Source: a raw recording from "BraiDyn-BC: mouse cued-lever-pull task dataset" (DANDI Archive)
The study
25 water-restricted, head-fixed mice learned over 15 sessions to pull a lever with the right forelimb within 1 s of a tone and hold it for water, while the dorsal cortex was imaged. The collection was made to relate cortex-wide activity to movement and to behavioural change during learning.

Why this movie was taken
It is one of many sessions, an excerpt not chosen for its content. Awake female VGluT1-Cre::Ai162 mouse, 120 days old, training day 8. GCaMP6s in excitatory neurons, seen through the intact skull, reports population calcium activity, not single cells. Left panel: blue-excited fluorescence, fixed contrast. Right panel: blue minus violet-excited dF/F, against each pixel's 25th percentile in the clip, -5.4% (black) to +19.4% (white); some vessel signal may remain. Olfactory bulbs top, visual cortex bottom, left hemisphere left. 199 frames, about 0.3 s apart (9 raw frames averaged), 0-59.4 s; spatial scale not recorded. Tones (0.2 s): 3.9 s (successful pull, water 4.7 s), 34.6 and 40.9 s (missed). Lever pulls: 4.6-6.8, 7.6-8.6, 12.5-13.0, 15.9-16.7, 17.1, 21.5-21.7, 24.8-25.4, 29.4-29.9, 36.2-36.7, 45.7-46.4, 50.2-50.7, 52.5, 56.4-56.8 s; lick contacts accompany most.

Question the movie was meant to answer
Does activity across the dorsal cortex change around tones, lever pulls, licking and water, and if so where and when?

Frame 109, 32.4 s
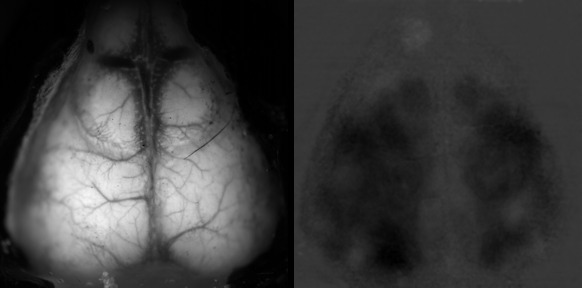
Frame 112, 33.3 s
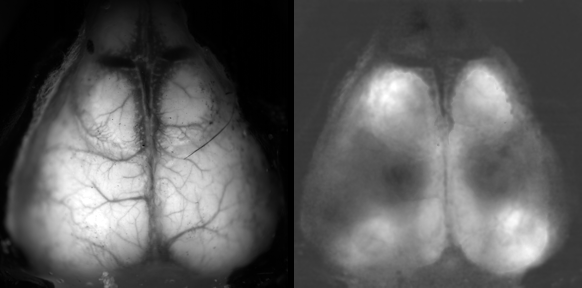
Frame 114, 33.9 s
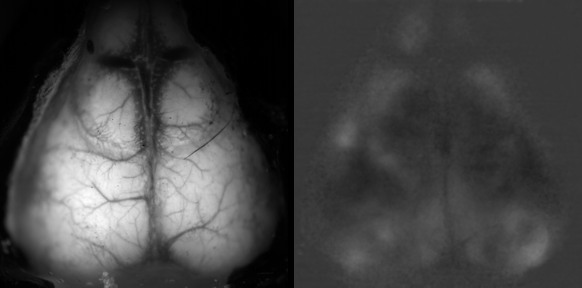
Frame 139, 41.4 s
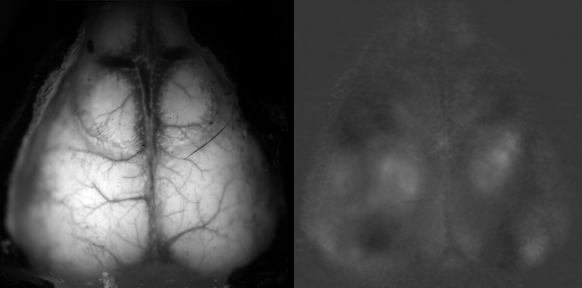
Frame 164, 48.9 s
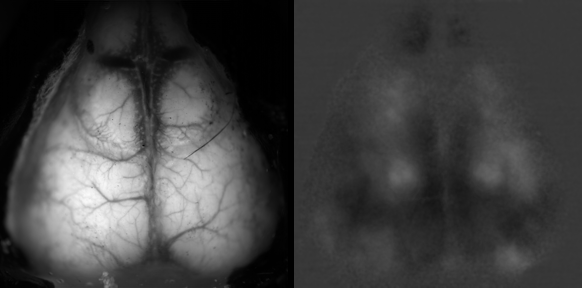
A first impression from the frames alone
Cortical cycle may keep a roughly 3-4.5 s rhythm through gaps where the expected pull is missing. Most listed pull onsets are about 3-5 s apart (12.5, 15.9, 21.5, 24.8, 29.4 s). Two long gaps, 29.4-36.2 s and 36.2-45.7 s, contain surges with no pull: frontal-visual-midline at 33.3 s, frontal-midline at 39.3 s and anterolateral frontal at 42.6 s. Taken together (29.4, 33.3, 36.2, 39.3, 42.6, 45.7 s), the events stay 3-4 s apart. Inference: a slow state or arousal cycle may set windows in which an untoned pull can occur, rather than each pull starting its own cortical sequence. The notes describe recurring patterns but not this preserved interval. The series is short, the surges differ in pattern, and I chose the events after seeing them.

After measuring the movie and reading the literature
Pull-free cortical surges, but no shared steady rhythm
In this one minute the mouse's cortex surged between lever pulls, but only one of eight regions had peaks that could be fitted to a 3-4.5 s beat through the gaps, and activity before the pulls did not mark when they would come.

Tests that could not be run come first: the full session at raw rate, pupil, breathing and face video were not available. The test the gating idea most needs, phase from activity before the pull alone, came out null here (0 of 5 regions, 10 pulls), with low power.

A water-restricted mouse trained to pull a lever after a tone also pulls without one. The reader saw cortical surges in two long pull-free stretches and proposed a 3-4.5 s cycle that keeps ticking and opens windows for pulls.

The surges are seen. Two of three named events are broad, at 33.3 and 39.3 s; the one at 42.6 s is confined to anterolateral frontal cortex after a missed tone. Half the medial-frontal peaks (9 of 18) lie away from pulls, as do some in 4 of 5 other movies.

The shared beat is not. Its chain can be drawn in 1 of 8 regional traces, frontal, and only by leaving out peaks at 35.7 and 44.7 s. Corrected for choosing among regions, chance gives such a chain in 5-7% of copies: suggestive, not strong. Midline power peaks at 2.2 s, and autocorrelation is marginal in one of six traces.

Limb cortex, olfactory bulb and, weakly, frontal cortex do carry excess power near 4 s. Removing pull-aligned activity takes away 70-87% of it in all six traces here; the other task movies agree in 12 of 18 traces. This ties the pace to pulls without showing which drives which.

The cause of the pull spacing is untested. The task imposed a 3-4 s wait, lengthened by any pull, and 8 of 12 uncued pulls followed a 2.9-4.3 s wait. But three other mice under the same rule did not show this (6 of 27), and this mouse waited 3.4 and 3.7 s at rest without trials. Learned timing, habit or its own motor pace all fit.

Processing: averaging nine frames and slow GCaMP6s blur fast events and cannot place a 3-4.5 s beat, though smoothing makes random fluctuation look wave-like, which the AR(1) comparison allows for. Baseline and display scaling do not shift peaks; the unsubtracted panel agrees. The one-minute excerpt, with few cycles, could create an apparent rhythm by chance.

PMC9671502, opened, already reports self-initiated pulls at narrow phases of 0.2-0.6 Hz cortical oscillations, a learned 3 s lockout, and oscillations probably enforced by repeated pulls. What would be new, a clock running through gaps, is not supported in this one clip of one mouse.

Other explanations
A. Slow state cycle gates pulls (the reader's), about 8%. For: two-sided phase-locking at 0.2-0.36 Hz here in 4 of 5 traces; frontal chain; published pull phase preference. Against: that filter uses data after the pull, and the before-only test is null; medial-frontal surges precede pulls at chance (0.44 vs 0.42, p 0.50), although above chance in GC130 (0.71 vs 0.47, p 0.043) and day-15 rest (0.38 vs 0.13, p 0.038), uncorrected.
B. Broadband fluctuation plus event selection as the whole account, about 10%. Cross-region chains arise in 20% of phase-random copies. Against: limb and bulb power excess.
C. Tone responses fill gaps, about 5%. Tones at 34.6 and 40.9 s precede 35.4 and 42.6 s events; 33.3 and 39.3 s precede their tones.
D. Whisking, pupil or breathing drives gap surges: untested, cannot be excluded. Body load is low (0.4, 0.4, 0.6 in the three 2-s bins). Compatible with the best explanation.
E. Vessel, motion or processing artefact, under 5% for the surges (bilateral, area-shaped, also in the left panel). Sinus brightening at 45.6 and 50.4 s is residual vessel signal.

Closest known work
PMC9671502 (opened passages) is nearest. Same: widefield calcium and self-initiated lever pulls; pulls at narrow phases of slow oscillations, session-average peaks mostly 0.2-0.6 Hz; four of six mice learned a 3 s lockout with intervals peaking at 3 s; authors say oscillations are likely enforced by repeated recent pulls. Differs: uncued task, many sessions, phase fitted to the 5 s before pulls and positive, unlike our small before-only test. Left as new: only a preserved interval through pull-free gaps, which is not supported here.
PMC12307678 (opened passages): same dataset and interval rule.
PMC6510533 (abstract only): bilateral ongoing fluctuations, strongest near the midline, without stimuli or overt behaviour.
PMC11759285 (abstract only): mice and rats time lever presses to learned intervals, 12-60 s.

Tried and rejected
Shared autocorrelation peak. Medial-frontal surge as pull trigger in this clip. Spectrum of 30-45.6 s: peaks disagree (frontal 10 s, medial-frontal 2.2, retrosplenial 5.0, limb 4.2, bulb 10, global 2.2). Before-only phase test added on checking: null. Task interval as sole pacemaker: weakened by three other mice and by rest. My earlier count of pull-free surges in 5 of 5 movies used a looser rule; the stricter count is 4 of 5. Positive control for the spectral test: it finds limb/bulb excess at 4.0-4.3 s. Not possible here: full session at raw rate, pupil, breathing, face video. A check failed on an import.

